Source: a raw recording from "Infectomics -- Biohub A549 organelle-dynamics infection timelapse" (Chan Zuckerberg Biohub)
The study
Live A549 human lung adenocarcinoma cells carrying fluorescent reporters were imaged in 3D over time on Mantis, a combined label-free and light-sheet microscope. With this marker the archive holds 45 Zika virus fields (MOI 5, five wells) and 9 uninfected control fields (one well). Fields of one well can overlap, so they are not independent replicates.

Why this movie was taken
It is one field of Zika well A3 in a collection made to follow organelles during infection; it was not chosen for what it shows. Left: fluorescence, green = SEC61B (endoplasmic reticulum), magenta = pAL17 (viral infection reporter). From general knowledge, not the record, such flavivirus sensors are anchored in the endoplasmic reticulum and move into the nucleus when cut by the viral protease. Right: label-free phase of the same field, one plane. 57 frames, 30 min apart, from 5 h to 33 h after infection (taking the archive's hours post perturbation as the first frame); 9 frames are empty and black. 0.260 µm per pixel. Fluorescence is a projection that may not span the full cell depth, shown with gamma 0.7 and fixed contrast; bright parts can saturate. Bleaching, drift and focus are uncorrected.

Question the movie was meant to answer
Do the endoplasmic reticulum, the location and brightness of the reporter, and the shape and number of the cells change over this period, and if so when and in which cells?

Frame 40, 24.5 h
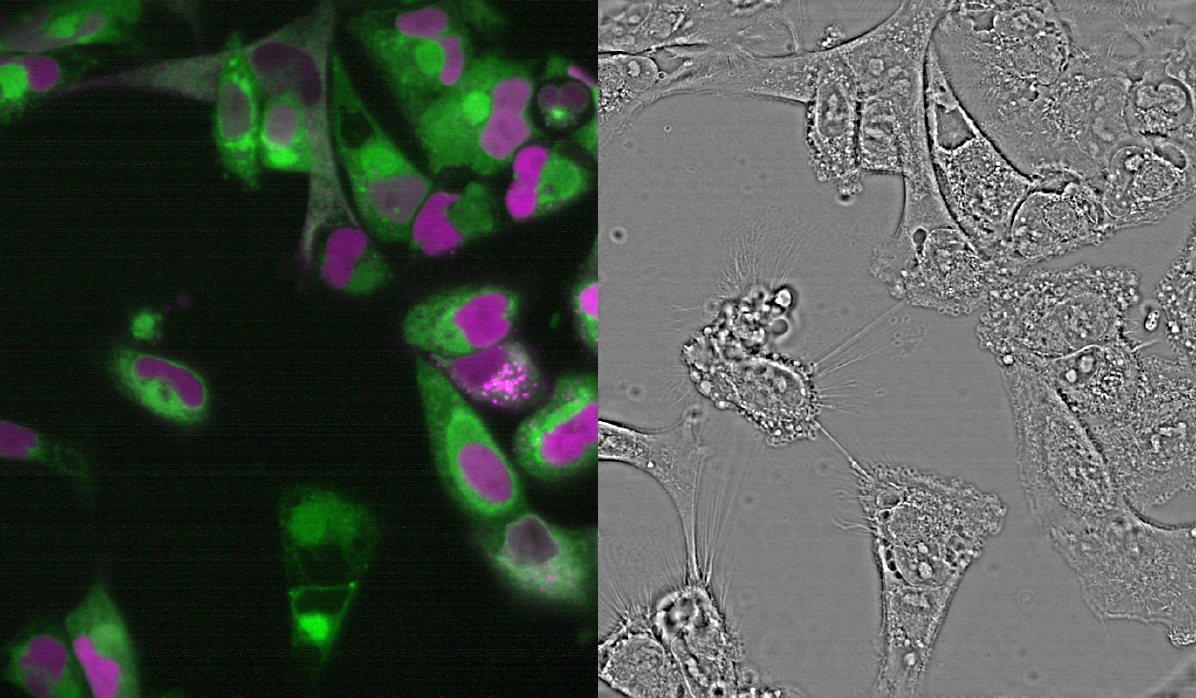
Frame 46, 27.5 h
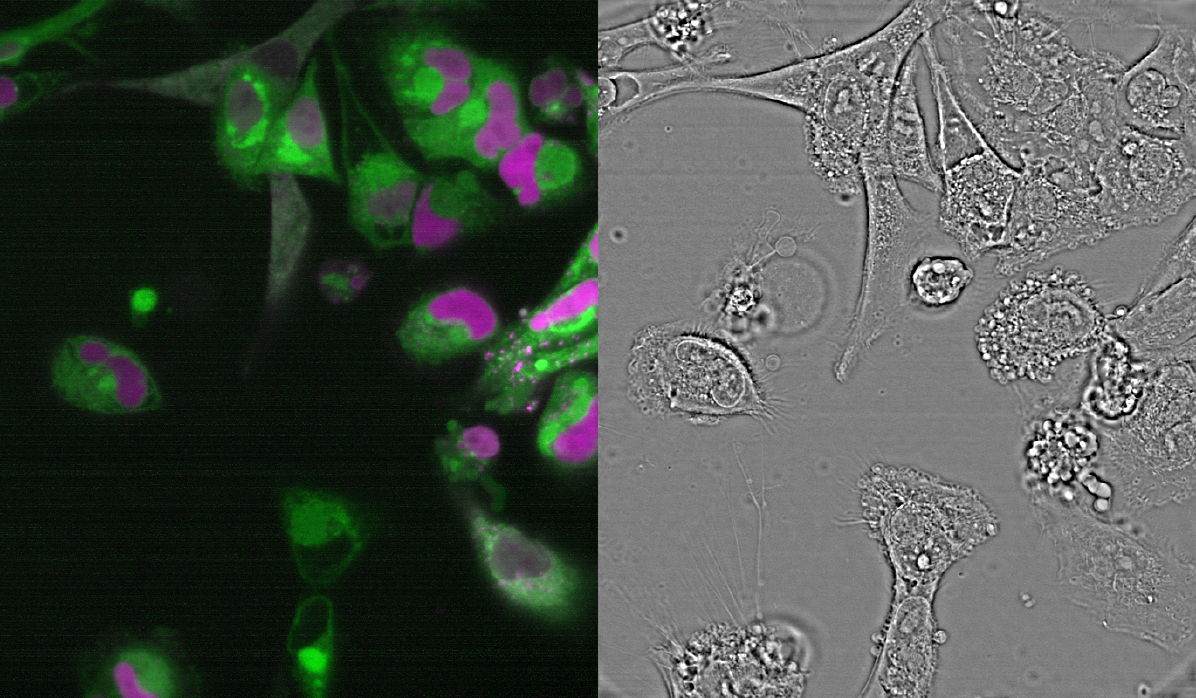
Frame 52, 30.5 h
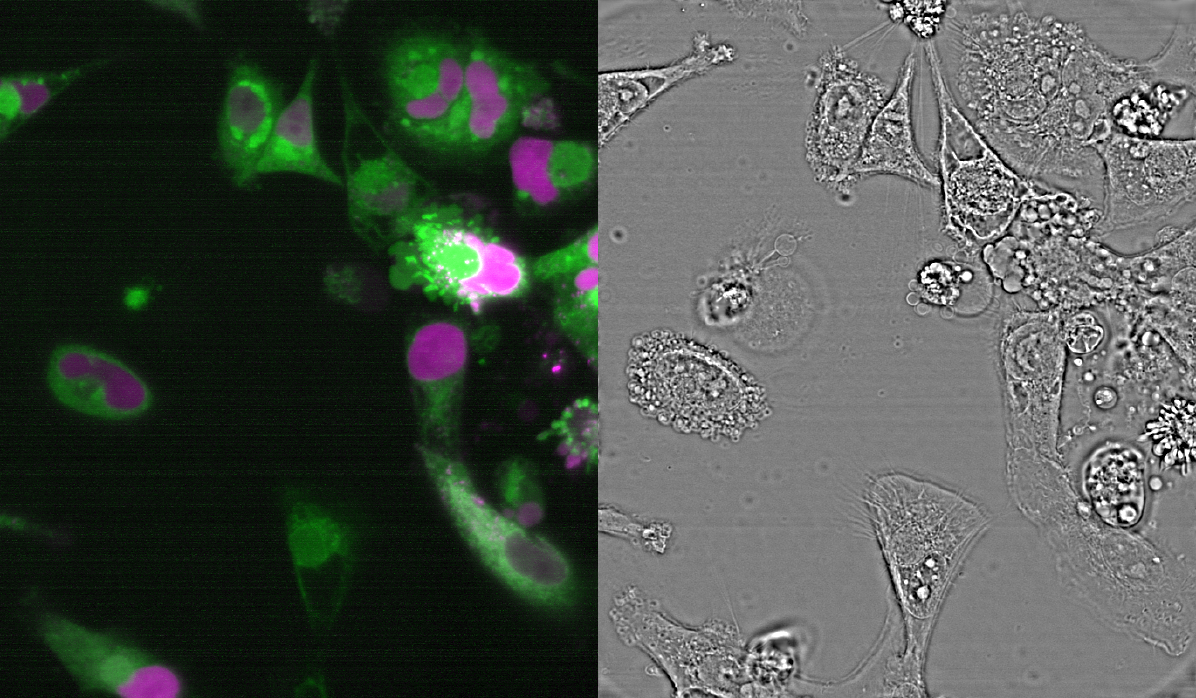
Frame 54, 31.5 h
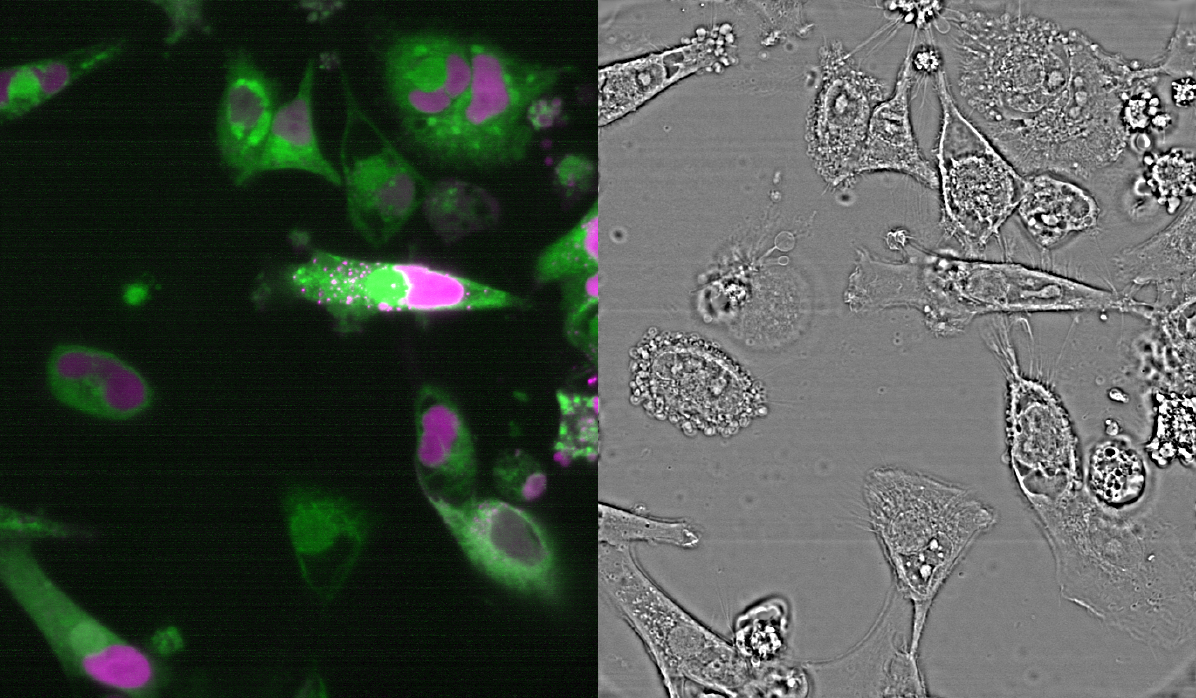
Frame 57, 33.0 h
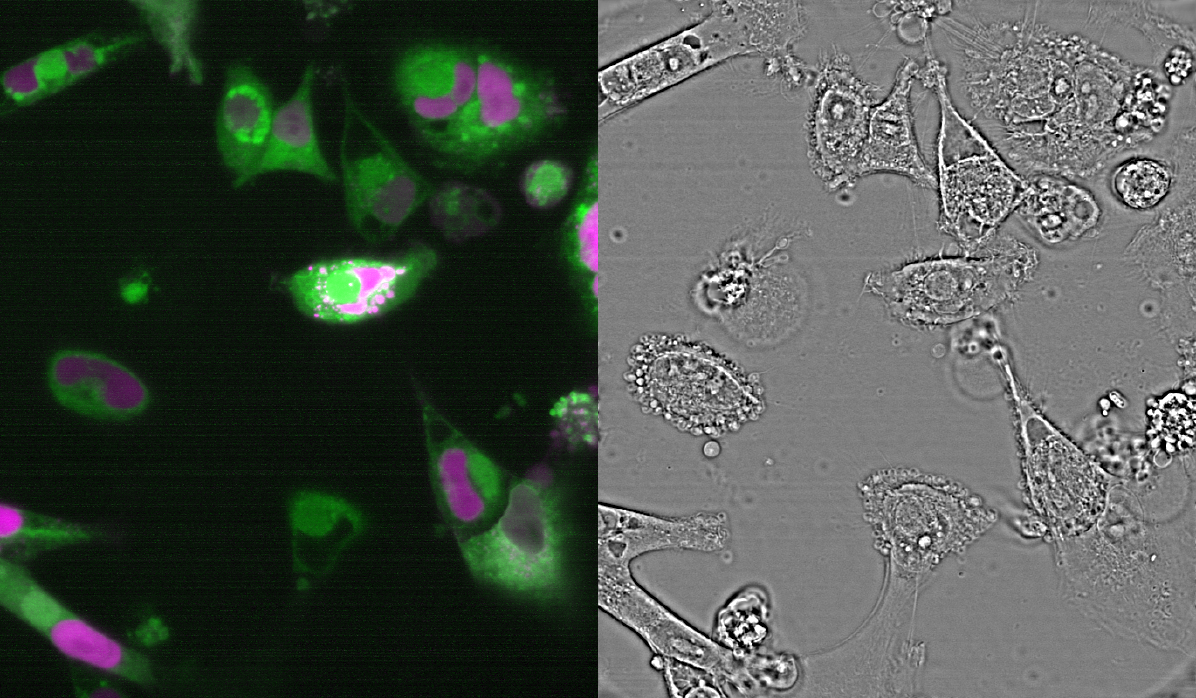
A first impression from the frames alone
The condensed ER ball outlives its cell by more than 8 h, while a ball-free corpse loses SEC61B in about 3 h. Seen: after the 24.5 h death the SEC61B ball remains a small compact body to the last frame, although the corpse has swollen a balloon and lost its nuclear pAL17. At 32-33 h the corpse of the 31.5 h death also shows a compact SEC61B body. The cell that died at 14.5 h without such a ball kept only a coarse mesh and lost it by 17.5 h. Inference: the ball is a cohesive, poorly soluble or tightly stacked membrane body rather than ER merely crowded by cell shape. If it contains replication sites, corpses could hold protected viral material. Differences in expression, depth and membrane rupture between corpses are alternatives.

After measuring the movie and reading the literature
One dead cell's ER ball lasts; four broke up
Of five Zika-infected cells followed for at least four hours after death from a living stage with a ball of endoplasmic reticulum, only one kept the ball whole (for 8.5 hours), and the 'ball-free' dead cell used as its contrast did not fade but most likely moved out of focus.

What could not be tested comes first: FRAP, extraction, electron microscopy and viral stains, which the 'cohesive ball' idea needs, are absent, and the one control field opened offers no long-followed corpse. What could be tested, whether balls generally stay whole after death, came out against the idea: 1 of 5.

Infected A549 cells here gather ER into a bright ball beside the nucleus. In the upper left cell, dead at 24-24.5 h, the ball is followed from life into the corpse and stays a single compact body for 8.5 h (solidity 0.95-0.97). Its disk signal was 174-244 before death, 218-242 soon after, and 139-169 from frame 48 on, unsaturated. Between frames 44 and 57 it lost about a quarter while the living neighbour lost half, which favours durability.

The contrast fails. The 14.5 h corpse held its signal (562 to 539, frames 20-25), then vanished in one step as phase sharpness fell (34.9 to 26.3) and green texture halved. Its blurred ring stayed in phase until 23 h. It most likely left the imaged depth.

Four other corpses traced to a living cell with a ball and followed for at least 4 h did not keep it: main centre (compact for 2.5 h, then mesh), B4 'a', B4 'right' and B2 'b'. B4 'a' was as bright as the surviving ball. The other three were dimmer, which weakens them, and B2 'b' had a ring-like ball. The link from living cell to corpse in B4 'a' spans a 30 min jump. B2 'c' broke up within an hour. Against my reading, the main upper-right corpse is compact at 1.5 h, an untraced B4 corpse keeps a lump for 2.5-3 h and two untraced B2 corpses are compact at the end. Mesh-type corpses also keep SEC61B for hours: B2 'b' 400 to 241 over 6.5 h, an A4 corpse 625 to 469 over 7 h (its living state was not established).

Could the projection have produced this? It probably produced the 14.5 h 'loss', and caused the ball's one-frame dip at frame 43. A flattened view can hide gaps in a ball or merge pieces, and corpses that rise are lost, which favours low-lying remnants. It is unlikely to create a body seen over 8.5 h in one place.

Cause is inferred: membrane-anchored SEC61B stays with membrane, and tearing at death may set the outcome; the surviving cell blebbed too, and blebbing was not measured. The nearest paper opened, PMC10754076, describes the living-cell aggregates; a search of its text found nothing on death. New is only the post-mortem fate in five cells.

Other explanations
1) The ball is intrinsically cohesive or poorly soluble (first reader). For: 1 of 5 stayed a single body of solidity 0.95-0.97 for 8.5 h and lost less SEC61B than a living neighbour. Against: 4 of 5 broke up. The needed tests (FRAP, detergent extraction, EM, viral stains) cannot be run here. About 10 % as a rule; about 20 % for a subset of balls.
2) Focus explains the 'loss' in the 14.5 h corpse. Texture and phase sharpness drop together in one step. About 90 % for that comparison. A second corpse, B2 'a', also vanishes in one step as its phase image blurs. It does not explain the ball itself.
3) Brightness difference: B4 'right', main centre and B2 'b' were dimmer before death (disk about 40-105), so their remnants were easier to lose; B4 'a' was as bright (179-214 against 174-244) and still broke up. Partial.
4) The remnant is the whole ER collapsed at death rather than the old ball. Position and size are continuous over frames 39-42, but frames are 30 min apart and the signal rises at frame 41, so some added ER is likely. About 20 %.
5) Protected viral material in corpses: not testable; no viral RNA or protein is imaged.

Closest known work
Nearest: PMC10754076 (opened; passages read): Zika and other flaviviruses gather host ER into large bright perinuclear 'main replication compartments' of 50-300 µm², with NS proteins and dsRNA. Same: a dense perinuclear ER ball in living infected cells. Differs: its fate after death. A text search for 'death', 'dead', 'FRAP' and 'detergent' matched nothing; I did not read the whole paper. What is left as new: one ball followed whole for 8.5 h in a corpse, and four that broke up.
PMC9640912 (opened; passages): ER-anchored reporter freed to the nucleus by flavivirus protease, with rising ER signal. Same sensor logic; no corpses in the passages read.
PMC7708840 (abstract only): Zika-induced dense tubular ER matrix. PMC8435300 (abstract only): EM of deranged ER viral factories. PMC6562800 (abstract only): detergent-resistant ER membranes with hepatitis C proteins. None of these abstracts concerns ER after death.

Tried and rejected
Duplicated or nearly identical consecutive frames: none; only frame 9 is black in every movie. Saturation of ball A: none. Bleaching: cannot explain a one-frame loss in the 14.5 h corpse. The bright mid-right cell at 29-33 h as a corpse: rejected, it blebs and respreads. First neighbour reference was contaminated by the ball and replaced. Aperture totals of the 14.5 h corpse after frame 25 include neighbours and are not used; green texture partly returns at frames 30-34 (0.025-0.035), probably from living cells beneath. Fragment counts have limits: late B2 'b' and main centre frames join into one low-solidity component (0.60-0.63 and 0.78-0.83), so solidity and the images were used together.

